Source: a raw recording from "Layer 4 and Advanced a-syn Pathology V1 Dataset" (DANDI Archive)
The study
Alpha-synuclein preformed fibrils, which seed Lewy-like aggregates, were injected into mouse primary visual cortex (V1). Neuronal calcium was then imaged in vivo, in layer 4 at 3-6 months and in another mouse line at an advanced stage. Files do not say which mice got fibrils or were controls.

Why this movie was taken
It is one of many runs, visually stimulated or spontaneous, collected to follow V1 activity; it was not chosen for its content. Live Scnn1a-Cre:GCaMP8s mouse 1151, 5 months after injection, two-photon imaging. GCaMP8s, mainly in layer 4 excitatory neurons, brightens when they fire; it does not label aggregates. Left: fluorescence. Right: same field, dF/F against each pixel's 30th percentile, 0% (black) to +79% (white); speckle is noise, embossed edges are tissue motion. The run is labelled DG, read as drifting gratings; stimulus times are not stored. Raw frames 112-711 of 1500 (10 Hz), 4 averaged per frame: 150 frames, 0.4 s apart, 0-59.6 s of clip time. Rigidly aligned, smoothed, fixed contrast; bleaching uncorrected. Averaging blurs fast events. Spatial scale unrecorded; view may be rotated or mirrored.

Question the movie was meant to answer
Which cells or regions, if any, change in fluorescence during the run, when, and are changes isolated or shared?

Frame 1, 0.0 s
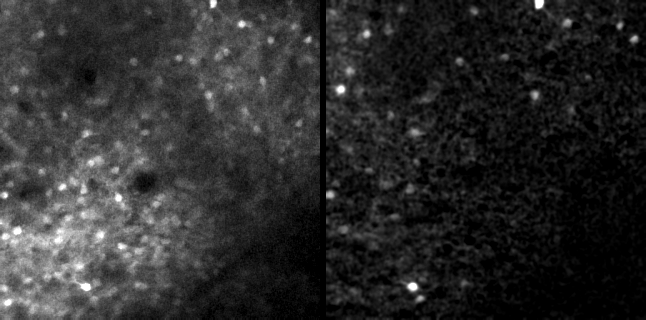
Layer 4 excitatory neurons of mouse primary visual cortex are the main recipients of visual thalamic input, which they pass on to other cortical neurons, largely in layers 2/3. When one fires, voltage-gated channels admit calcium, GCaMP8s binds it and brightens, and the signal fades as calcium is pumped out, so each soma reports its recent spiking. Drifting gratings normally drive cells according to orientation and direction preference, so different subsets should take turns. The study asks whether seeded alpha-synuclein pathology alters this activity, but aggregates are unlabelled here and this mouse's treatment is unknown.

At this moment activity is sparse. Against each pixel's own low baseline, a couple of dozen compact, soma-sized spots stand out, and only a few are strongly raised: one within the densely labelled patch, one cut off by the field border, and one in the dimmer tissue on the patch's side of the field. Many somata in that patch are bright in raw fluorescence yet near baseline in dF/F, so their brightness probably reflects expression, focus or resting calcium rather than current firing. The surrounding neuropil shows only weak, patchy elevation, with no field-wide wave. Dark round gaps are probably blood vessels. Whether a grating is showing cannot be told.

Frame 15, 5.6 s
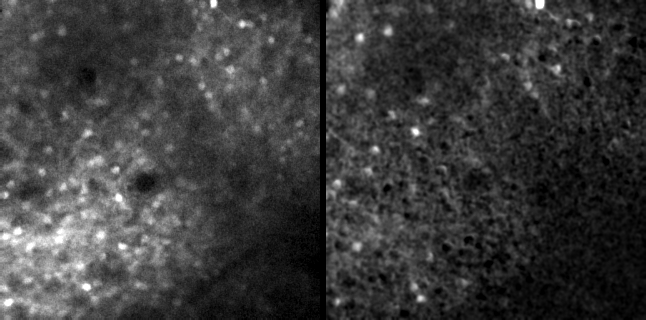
Individual layer 4 neurons take turns, and twice the tissue around them brightens together. The strongly active neuron in the dense patch stays near the top of the scale until about 2.8 s, then declines over several seconds, to roughly half by 4.8 s. GCaMP8s falls faster than that once spiking stops, so its firing probably tapered off. In the dimmer tissue, one border-side neuron fades by 3.2 s, two others peak together at 2.0 s and fall back within about 1.5 s, and another climbs to its peak at 4.8-5.6 s. The neuron at the field edge stays high throughout. Such staggered timing would fit differently tuned cells, but spontaneous firing could produce it too.

Neuropil lifts briefly across the field at 1.6 s, without visible displacement, which favours shared synaptic input. It lifts again from 4.8 s and more strongly by 5.6 s. Shared input or arousal during a body movement could cause this second lift, but paired bright and dark soma edges show displacement, and a focus shift could add to it. Somata newly bright at 5.6 s, and a thin process beside the edge neuron, are therefore not yet secure evidence of firing.

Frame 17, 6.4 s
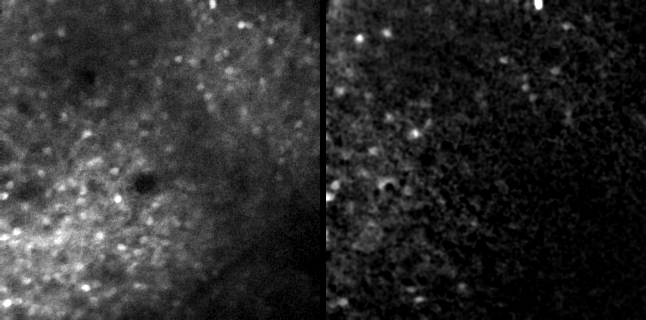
The shared brightening falls by about half while several layer 4 neurons stay elevated. Neuropil is still raised at 6.0 s, then drops by 6.4 s, furthest in the sparse area and in the dense patch, with most of the remaining lift in the dim tissue. Falling synaptic or arousal-related drive could contribute, but displacement edges reappear and raw somata soften, so tissue movement probably accounts for part of so abrupt a change.

Against that fall, two neighbouring neurons in the dim tissue and one at the margin of the dense patch remain bright, as does the cell at the field edge. Their calcium is therefore probably raised independently of the shared change, through continued firing or incomplete clearance. A neuron deep in the sparse area, newly bright at 5.6-6.0 s, falls to about half by 6.4 s, as a short burst would. A soma in the dense patch present at 6.0 s is lost at 6.4 s, leaving a diffuse glow; it may have stopped firing or left focus. The new crescent nearby is probably a displaced soma, and displacement may also exaggerate the bright spot at the border, which was already raised before.

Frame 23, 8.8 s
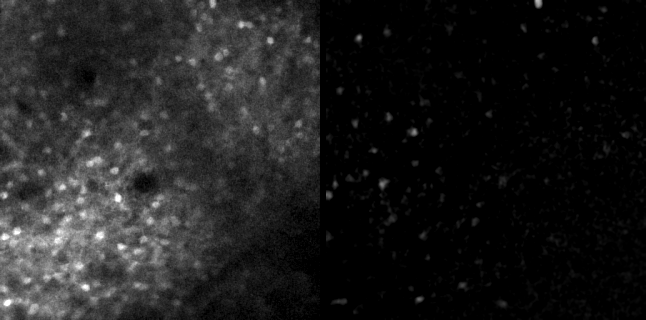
The layer 4 neurons that outlasted the shared brightening now decline one by one as calcium clears. Of the border-side pair in the dim tissue, one is down to less than half by 7.6 s, while its partner holds until 7.2 s and then fades. The neuron at the dense patch's margin stays strong until about 8.4 s, and a close neighbour rises only briefly, peaking at 6.8 s. Such unequal durations suggest that some cells kept firing longer, since clearance alone should be similar between them. The crescent in the dense patch fills into a compact spot by 7.2 s, supporting a displaced soma. The edge cell remains high to 8.4 s, then loses nearly half its signal by 8.8 s. In the sparser labelled area across the field, another soma becomes visible by 8.4 s and persists, modestly, at 8.8 s.

Neuropil subsides gradually, then falls below baseline nearly everywhere at 8.8 s, while raw somata remain distinct. Less shared synaptic input could contribute, but a small focus change could dim the whole field so quickly, so the weaker soma signals at 8.8 s may overstate the loss of firing.

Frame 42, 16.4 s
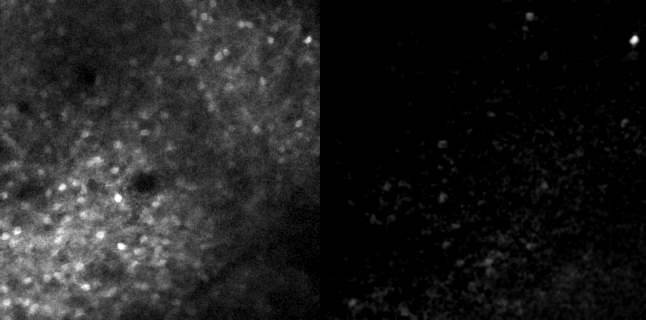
Firing shifts to the sparsely labelled area, where layer 4 neurons again rise at different times. The field-edge cell falls through 10.0 s to baseline by 11.2 s; its soma stays visible in raw fluorescence, so it has probably stopped firing rather than left view. By 10.0 s a neuron near it is strongly raised and another more moderately. Both weaken by 11.2 s, but the first rises again at 14.0 s, suggesting a second bout. The soma noted at 8.4 s has faded by 11.2 s.

A neuron near the field's outer border climbs from faint at 11.2 s to strong by 12.0 s and stays high to 16.4 s, which probably needs repeated spiking. Another along that border peaks around 14.0 s and decays. The dense patch stays mostly quiet, apart from one inner-side neuron that rises with a brief local neuropil lift at 12.4 s.

Neuropil also lifts at 9.6-10.0 and 13.6-14.0 s, except in the dim tissue, and drops to its lowest near 16 s. With the lifts at 1.6 and 5.6 s, these peaks are about 4 s apart. Such regularity would fit repeated stimulus presentations, though stimulus times are missing and focus shifts may contribute. The border neuron stays bright through the drop at 15.2 s, so its response is separable.

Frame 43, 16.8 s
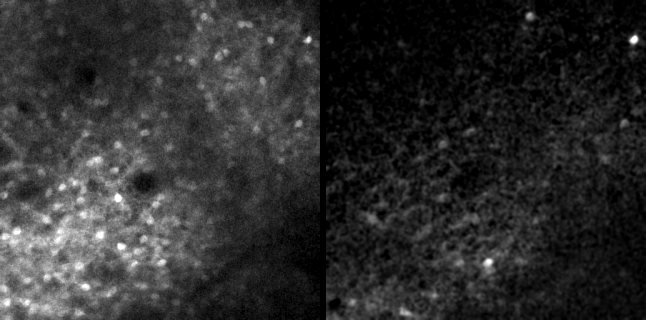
A layer 4 neuron at the margin of the dense patch probably fires a burst just as the shared signal returns. Its soma was only faintly raised at 16.4 s, but by 16.8 s it is strongly bright in the same place, and it also stands out in raw fluorescence. A rise within 0.4 s fits rapid calcium entry during spiking and GCaMP8s's fast onset. A close neighbour rises only slightly, so the strong response is not shared by all adjacent cells. A second soma, at the patch's outer edge and cut by the field border, rises in the same step.

Neuropil climbs steeply from its low across much of the field, most in and around the dense patch. Raw somata stay about as sharp as before and there is little displacement, so shared synaptic or arousal-related input is more likely here than in the lift at 5.6 s. A focus change along the depth axis cannot be excluded, and persistence of the margin neuron followed by decay would favour firing. The outer-border neuron stays high, its calcium still separable from the shared change.

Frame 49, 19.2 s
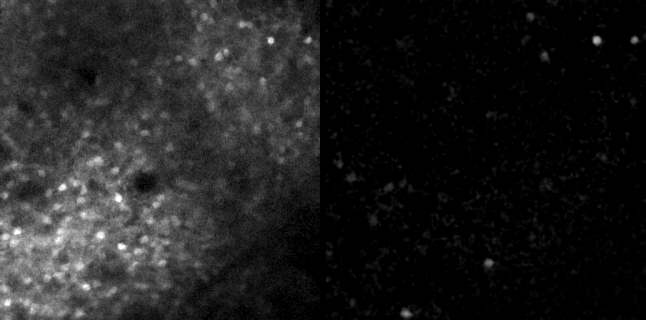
Firing in the sparse area passes from one layer 4 neuron to another. The outer-border neuron stays strong until about 18.0 s, then declines clearly by 19.2 s as calcium clears. Its neighbour is faint at 17.2 s, peaks near 18.0 s and remains high. The offset fits different tuning or inputs, though without stimulus times spontaneous firing remains possible.

The dense-patch margin neuron stays strong to 17.2 s, then fades gradually to a moderate signal by 19.2 s. This persistence and decay, through changes in the surrounding signal, strengthens the case for a firing burst over a brief focus artefact. A soma at the patch's outer edge, cut by the field border, also stays raised.

Neuropil brightens at 17.2 s, falls unevenly by 18.4 s, with the strip from the patch margin to the sparse area dimming last, returns weakly at 18.8 s and drops again. Regional synaptic input could vary this way, but so could tilting focus. Faint somata at 19.2 s are not yet secure responses.

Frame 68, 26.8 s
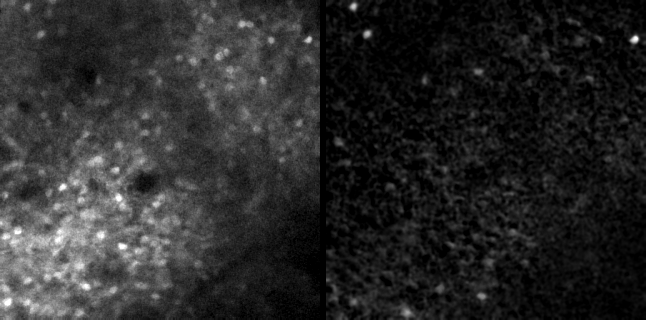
Layer 4 firing again changes hands, with one neuron returning for another bout. The outer-border neuron partly recovers by 20.0-20.4 s and is faint by 23.2 s, then is strongly raised from 24.4 s, peaking near 25.6 s. Such a rebound points to renewed spiking rather than slow clearance. Its neighbour fades steadily and does not rejoin it, so the two are only transiently co-active. In the dim tissue, a border-side soma appears by 23.2 s and a second is clear by 25.6 s; both stay high. They are not the pair active near 6 s: the first lies just beside one of those cells, and was itself raised in the opening seconds.

Around the dense patch, the soma cut by the field border peaks at 21.6-23.6 s and then declines. The margin neuron slowly loses its calcium signal, while another soma nearby rises by 23.2 s, stays high to about 25.2 s and then weakens.

Neuropil brightens at 21.6 s in dense and sparse areas alike and again at 22.8 s, falls by 24.0-24.4 s, then lifts at 24.8 and 26.8 s, a less regular sequence than before. Shared synaptic input is possible, but embossed texture at 26.8 s implicates movement in the last lift.

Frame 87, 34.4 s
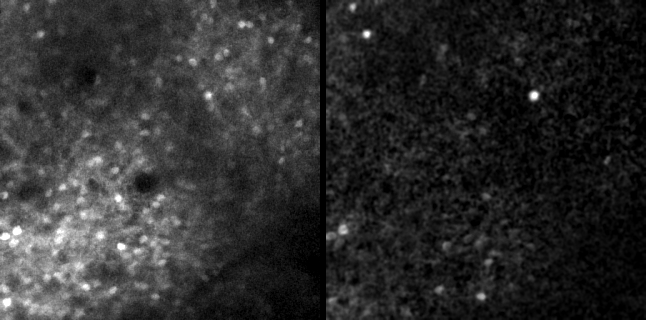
Activity leaves the outer-border neuron and appears in a different layer 4 neuron on the inner edge of the sparse area. The first loses calcium over several seconds, from strong at 26.8 s to barely visible by 32.0 s. The second rises by 32.0 s, weakens at 33.2 s and is much brighter at 34.4 s in both raw fluorescence and dF/F, which suggests two bouts of spiking.

The border-side pair in the dim tissue remains raised throughout, one strongly and its partner weaker by the end. GCaMP8s decays far faster than this, so repeated firing is more likely than slow clearance, perhaps ongoing activity rather than brief tuned responses. In the dense patch, one soma brightens briefly at 29.2 s, an outer one persists and peaks near 32.0 s, and a close pair at the field border rises at 34.4 s.

Neuropil collapses at 28.0 s, lifts broadly at 29.2 s and falls by 30.4 s; shared input or focus shifts could explain this, but the border-side pair stays bright through both.

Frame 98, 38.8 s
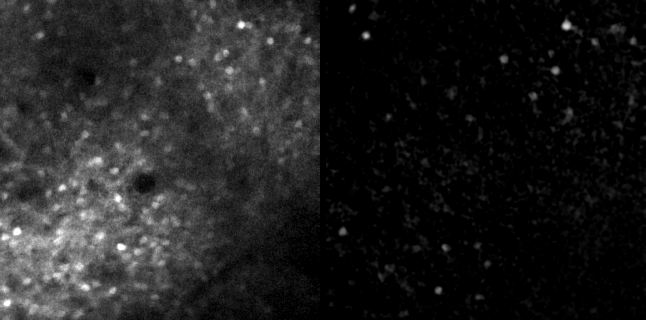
Firing spreads across the sparse area as the inner-edge layer 4 neuron falls quiet. That cell stays strongly raised to 36.8 s, then loses calcium and is faint by 38.8 s. As it declines, several neighbours rise at staggered times: the outer-border neuron active from about 12 to 30 s returns, peaking at 37.2 s; two deeper in the area are clear at 38.0 s, of which one fades within 0.8 s; and another near the field border becomes the brightest at 38.8 s. This loose clustering suggests partly shared input, perhaps a stimulus change, though spontaneous firing would also fit.

In the dense patch, one of the close pair at the border strengthens to 36.8-37.2 s while its partner fades early, so the two are not locked together. The stronger cell then declines. The stronger border-side neuron in the dim tissue stays high to 38.0 s and is moderately raised at 38.8 s.

Neuropil stays raised from about 34 s, peaks at 37.2 s and drains over the next 1.6 s, and long-active cells dim with it, so a focus shift may exaggerate their decline. The border neuron's rise against that drop is better evidence of firing.

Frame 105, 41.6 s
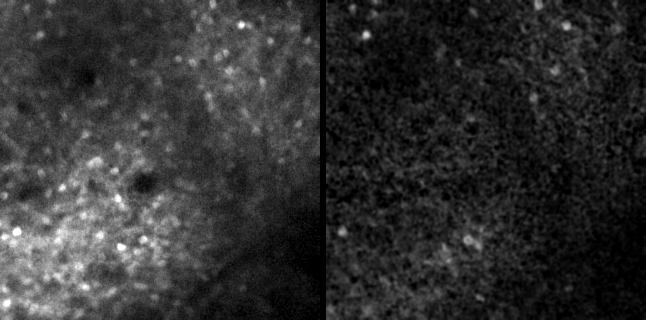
A few layer 4 neurons keep calcium raised through a quiet spell, the field-edge neuron comes back, and then shared signal returns abruptly. Neuropil stays mostly low until 41.2 s, apart from a small lift at 40.4 s, and rises across nearly the whole field by 41.6 s. Synaptic or arousal-related input could produce this, but the tissue shifts and raw somata soften, so movement or focus probably contributes.

The edge neuron, at baseline from about 11 s until the mid-30s and only weakly raised since, is clearly up again by 40.4-41.2 s, which points to renewed firing after a long silence. The strong border-side neuron in the dim tissue stays bright throughout. The dense-patch neuron at the field border recovers by 40.0 s and stays raised to 41.2 s, suggesting renewed firing while the neuropil is quiet. In the sparse area, the neuron near the border remains active, the inner-edge cell partly recovers at 40.0-40.4 s before fading, and a deeper neighbour is briefly raised near 40.0 s.

At 41.6 s, a ring-shaped soma appears inside the dense patch, also newly bright in raw fluorescence. GCaMP is usually kept out of the nucleus, so the ring fits calcium-bound indicator in cytoplasm. Firing is likely, though refocusing could also reveal the cell.

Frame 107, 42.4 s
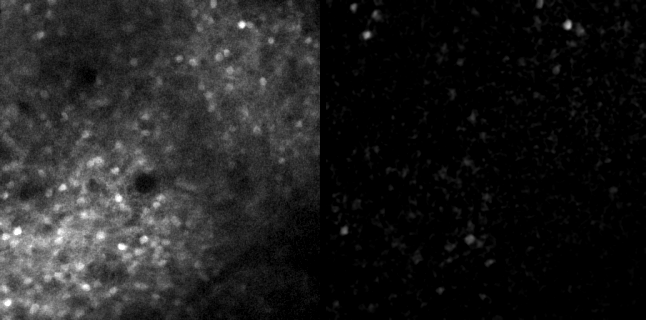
The shared brightening collapses within about 0.8 s, leaving a small set of layer 4 neurons with raised calcium. Neuropil is still lifted at 42.0 s, but embossed soma edges now run through and around the dense patch, showing tissue movement. By 42.4 s nearly the whole background is at or below baseline, while raw somata look sharper. Movement and refocusing therefore probably account for much of this change, although a brief arousal-related input accompanying the movement could have added real signal.

The sparse-area border neuron, the strong border-side neuron in the dim tissue and the dense-patch cell at the field border all outlast the drop, the last more weakly, so their activity is separable from it. The ring-shaped soma weakens at 42.0 s and returns as a filled spot at 42.4 s. Its persistence favours a real calcium rise, while the lost ring suggests that the focal plane now cuts the cell differently. Its immediate neighbour and one deeper sparse-area soma fade with the neuropil, so their responses are less secure.

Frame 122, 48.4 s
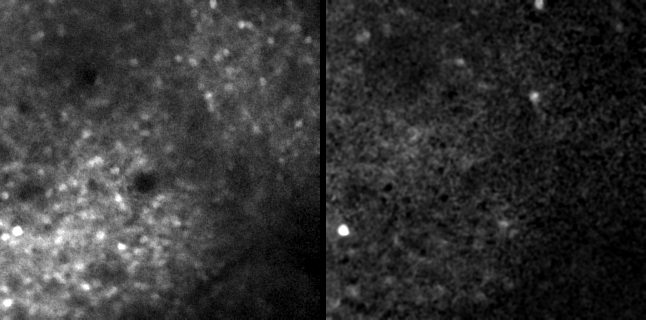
A neuron at the field border in the dense patch starts a stronger bout of firing while the layer 4 cells active before it lose calcium. Its soma is only moderately raised from 43.2 to 46.4 s, climbs sharply by 47.2 s and is the brightest in the field at 48.4 s. Because the rise begins while much of the surrounding neuropil is dark, it is probably true calcium entry from sustained spiking.

The sparse-area neuron near the border dims by 44.4 s and is largely lost by 48.4 s, and the strong border-side neuron in the dim tissue fades more slowly. The ring-shaped soma is gone by 45.6 s, as expected after a brief burst. In the sparse area, a deeper neuron is raised briefly at 45.6 s, and the inner-edge neuron active near 34 s returns, strengthening from 47.2 to 48.4 s. The field-edge neuron stays raised.

Neuropil lifts at 44.4-45.6 s while raw somata stay sharp, which favours shared input. It falls on the sparse side by 46.8 s, then brightens broadly at 48.4 s as raw somata soften, so focus or movement may add to the second lift.

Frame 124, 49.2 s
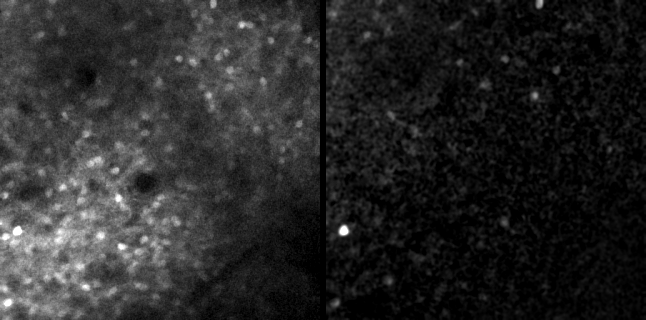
The dense-patch neuron at the field border keeps its calcium high while the shared signal around it drains away. Its soma stays compact and at the top of the dF/F scale throughout, so firing is probably continuing, although saturation would hide a modest change. Its independence from the falling background strengthens the case for a real burst.

Neuropil falls to about half on the sparse side and across the dense patch together by 48.8 s, and a little further by 49.2 s, while the dim tissue keeps the most. Waning shared input could do this, but raw somata sharpen over the same 0.8 s, so refocusing probably contributes.

In the sparse area, the inner-edge neuron weakens by 49.2 s, consistent with calcium clearance after its bout, while the field-edge neuron remains raised. A few neighbouring somata emerge faintly from 48.8 s; sharper focus could reveal them, so they are not yet secure responses. The dense-patch margin soma also fades.

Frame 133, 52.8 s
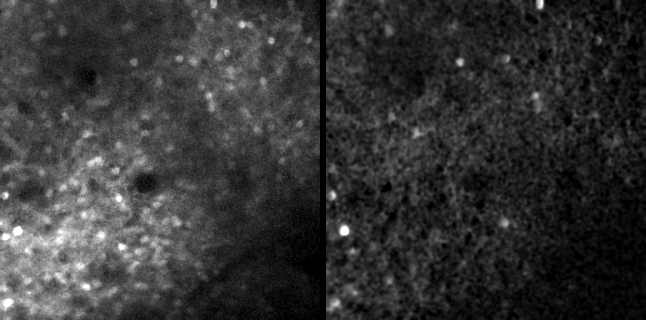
The dense-patch neuron at the field border keeps its calcium raised, while the inner-edge neuron in the sparse area falls and then recovers. The inner-edge soma is still raised at 50.4 s, although the neuropil around it is nearly dark, and drops to about half by 50.8 s, as brief spiking followed by clearance would explain. It stays faint to 52.0 s and is bright again at 52.8 s. A deeper sparse-area neuron is raised at 51.2 s and has largely faded into the background by 52.8 s.

Neuropil signal moves from the dim tissue at 50.4 s to the sparse side and a diagonal band by 51.2-52.0 s, then lifts from 52.4 s and broadly by 52.8 s. Regional input followed by shared synaptic or arousal-related drive is possible, but such opposing regional changes also fit tilting focus. The dense-patch neuron, the inner-edge neuron and the field-edge cell weaken and recover on nearly the same schedule, the dense-patch neuron leading by one step, so their rebound is not secure evidence of new spiking. Somata emerging in the dim tissue and at the dense patch's border by 52.8 s need to persist to count as responses.

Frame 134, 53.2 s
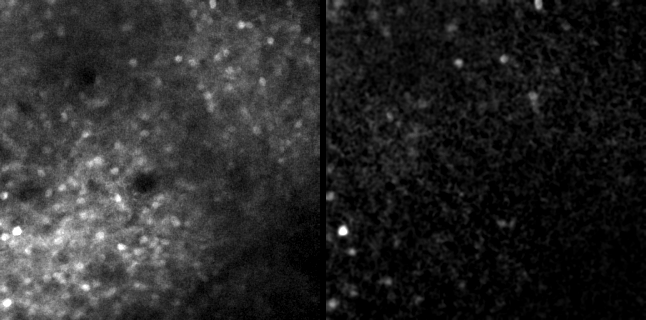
More than half of the shared signal drains away within 0.4 s, leaving a small set of layer 4 neurons with raised calcium. Neuropil falls across nearly the whole field, most completely in and beyond the dense patch, with a lift left in the dim tissue. The tissue had shifted slightly at 52.8 s, so movement may contribute, but raw somata barely change in sharpness, which leaves waning synaptic or arousal-related input as a likely part of the fall.

The dense-patch neuron at the field border stays at the top of the scale, so its calcium is still separable from the background. A weaker neighbour and two somata further along the border also outlast the drop, which makes them more credible responses, though 0.4 s is short. Near the sparse area's inner side, one soma holds and another is little changed as the background falls, while the inner-edge neuron weakens but stays visible. The soma at the dense patch's margin breaks into faint marks, so displacement could account for its loss as well as reduced firing.

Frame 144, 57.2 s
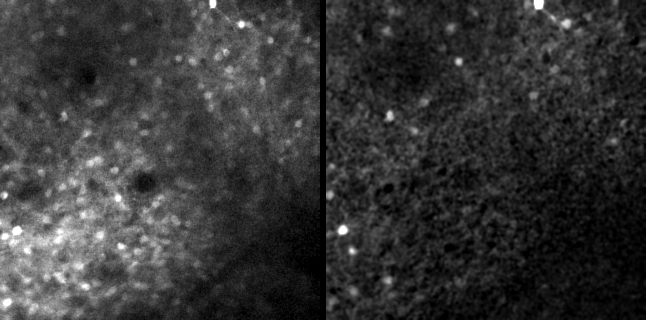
The field-edge neuron enters a stronger bout of firing, and calcium probably rises in one of its processes as well as its soma. The soma jumps to the top of the scale at 54.8 s and stays there at 55.2 s, while the neuropil is almost dark, which favours true calcium entry. A thin line leads from it toward a neighbouring soma, clear by 56.8 s and brighter at 57.2 s in raw fluorescence and dF/F. It follows the course of the fainter line seen beside this neuron at 5.6 s, so it is probably a real dendrite. Spikes spreading into it and opening calcium channels there could explain the signal, though refocusing may also help reveal it. The neighbour, the sparse-area neuron active near 39 s, brightens too, but contact between them is not shown.

In the dim tissue, a border-side neuron rises by 56.0 s against low neuropil and stays high, so firing is likely. The dense-patch border neuron remains strong. Of two somata near the sparse area's inner side, one brightens at 57.2 s and the other is lost.

Neuropil fades to a minimum at 55.2 s, then lifts broadly at 56.8-57.2 s; shared input or refocusing could contribute.

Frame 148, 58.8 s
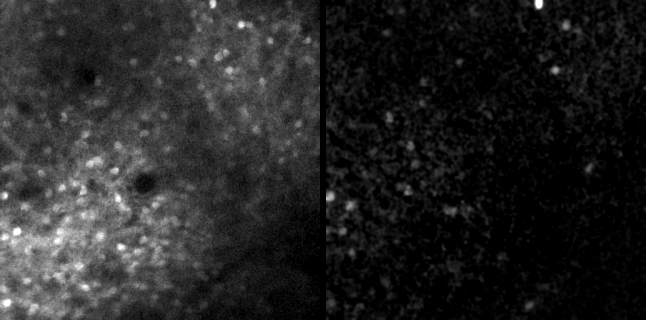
Two layer 4 neurons probably fire brief bursts at 57.6 s, one deep in the sparse area and one at the dense patch's margin. Both brighten sharply within 0.4 s in raw fluorescence and dF/F. The margin cell, partly ring-shaped, fades by 58.0 s and is lost by 58.8 s, while the deep sparse-area cell declines more slowly. It is the neuron that was briefly bright near 6 and 38 s. Thin lines diverge from its soma at 57.6 s and are gone by 58.0 s. They are probably dendrites invaded by spikes, whose high surface-to-volume ratio clears calcium faster than the soma, although displacement marks nearby mean a focus shift could also hide them. The neighbour at the end of the edge neuron's process also peaks at 57.6 s and then declines.

The field-edge neuron stays at the top of the scale, but its process fades by 57.6 s. The dense-patch border neuron loses calcium steadily to less than half by 58.8 s, suggesting that its long bout is ending. The active dim-tissue neurons also weaken.

Neuropil drains over about 1.6 s; raw somata are softest at 58.0 s and then sharpen, so refocusing may exaggerate the later declines. A modest soma beside the dense-patch border neuron appears at 58.4 s and holds despite that drop.

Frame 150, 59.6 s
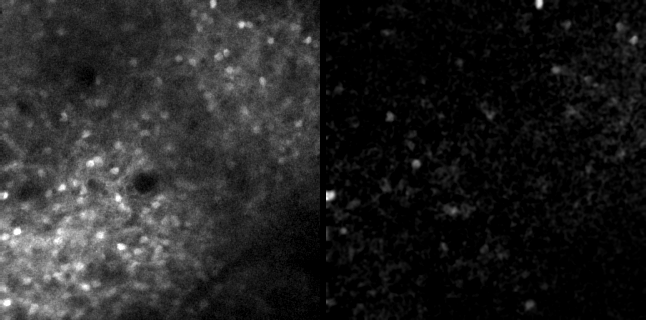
As the clip ends, layer 4 firing is again changing hands. At the dense patch's field-border edge, a soma cut by the border, distinct from the modest one noted at 58.4 s, reaches the top of the scale by 59.2 s and stays there, while that modest neighbour loses its calcium signal. Near the patch's inner margin, another soma climbs by 59.2 s and holds as the neuropil around it darkens, which favours calcium entry from spiking. In the sparse area, the outer-border neuron that fired in repeated bouts earlier returns at 59.2 s and holds, while two other neurons fade. The field-edge neuron remains strong.

Neuropil lifts weakly, then drains from the dense patch by 59.6 s but stays raised around the outer sparse area, through regional input or tilting focus.

Over the whole clip, the best-supported responses are individual bouts, some overlapping and several by neurons that fired before, superimposed on shared fluctuations. These recur roughly every 4 s, which suggests repeated visual drive, but movement and neural input are not cleanly separated. Without stimulus times, neither tuning nor an effect of pathology can be inferred.

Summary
Layer 4 excitatory neurons pass thalamic visual input on within V1, and calcium entering as they spike brightens GCaMP8s. Throughout the clip, a small, changing subset of these neurons carried raised calcium, and several returned after silence. At 0.0 s a cell cut by the field edge and a dense-patch neuron were among the strongest. The edge cell fell silent by about 11 s, returned by 40 s and was strongest from 54.8 s. From 10 to 30 s activity was prominent in the sparse area, where the outer-border neuron had repeated bouts; it returned at 37 and 59 s. A border-side pair in the dim tissue was raised from about 23-26 s, and its stronger member lasted to about 50 s. A dense-patch border neuron, active from 34 s, surged at 47-48 s and declined by 58.8 s, when another cell at that border took over.

Neuropil repeatedly brightened and fell across much of the field, with most major peaks near 4 s apart or its multiples (1.6, 5.6, 9.6, 13.6, 17.2 s; later 41.6, 44.8, 48.4, 52.8 and 57.2 s). Visually driven synaptic input is a likely contributor, since neuropil responds reliably to gratings in mouse V1 layer 2/3 (PMC5519560). Tissue movement or softening coincided with some peaks, such as 5.6, 41.6 and 48.4 s, but hardly with others, such as 17.2, 29.2 and 44.8 s.

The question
Partly answered. Individual neurons clearly change, mostly in separate, staggered bouts, with some overlap. The best evidence is somata that rise or persist while neuropil is low: the outer-border neuron through 15.2 s, a sparse-area neuron near the border at 38.8 s, the dense-patch border neuron at 47.2 s and the edge cell at 54.8-55.2 s. The margin neuron's onset at 16.8 s and later decay also support firing.

Shared changes span much of the field, sometimes unevenly between regions. Their 4 s rhythm argues for a neural, stimulus-linked part: the same period is strongest in two of three other grating runs examined, though less securely in each, and in neither of two spontaneous runs. Movement and focus still confound their size. Individual onsets were not clearly locked to that rhythm here. Without stimulus times or treatment identity, neither visual tuning nor a pathology effect can be judged.

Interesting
1. Some neurons hold calcium for many seconds, notably the dim-tissue border-side cell (about 23-50 s). Repeated spiking is likely; slow calcium handling is less so. Confidence is moderate. Cell-attached recording during imaging would separate them, and stimulus timestamps would show whether gratings drive the bouts.

2. A thin process lights up with the edge neuron at 56.8-57.2 s, along a line also visible at 5.6 s, and others with a deeper neuron at 57.6 s. Spikes may be invading dendrites. Confidence is low to moderate, because refocusing could reveal or hide them. Fast volumetric imaging with a calcium-insensitive red label would test this.

3. Many dense-patch somata are bright in raw fluorescence but near baseline in dF/F. This could reflect high indicator expression or raised resting calcium, or tonic firing hidden by the percentile baseline. Expression seems the simplest explanation, but confidence is low. Red-reference ratios or lifetime calcium imaging, followed by histology for aggregates in the same cells, could distinguish these.

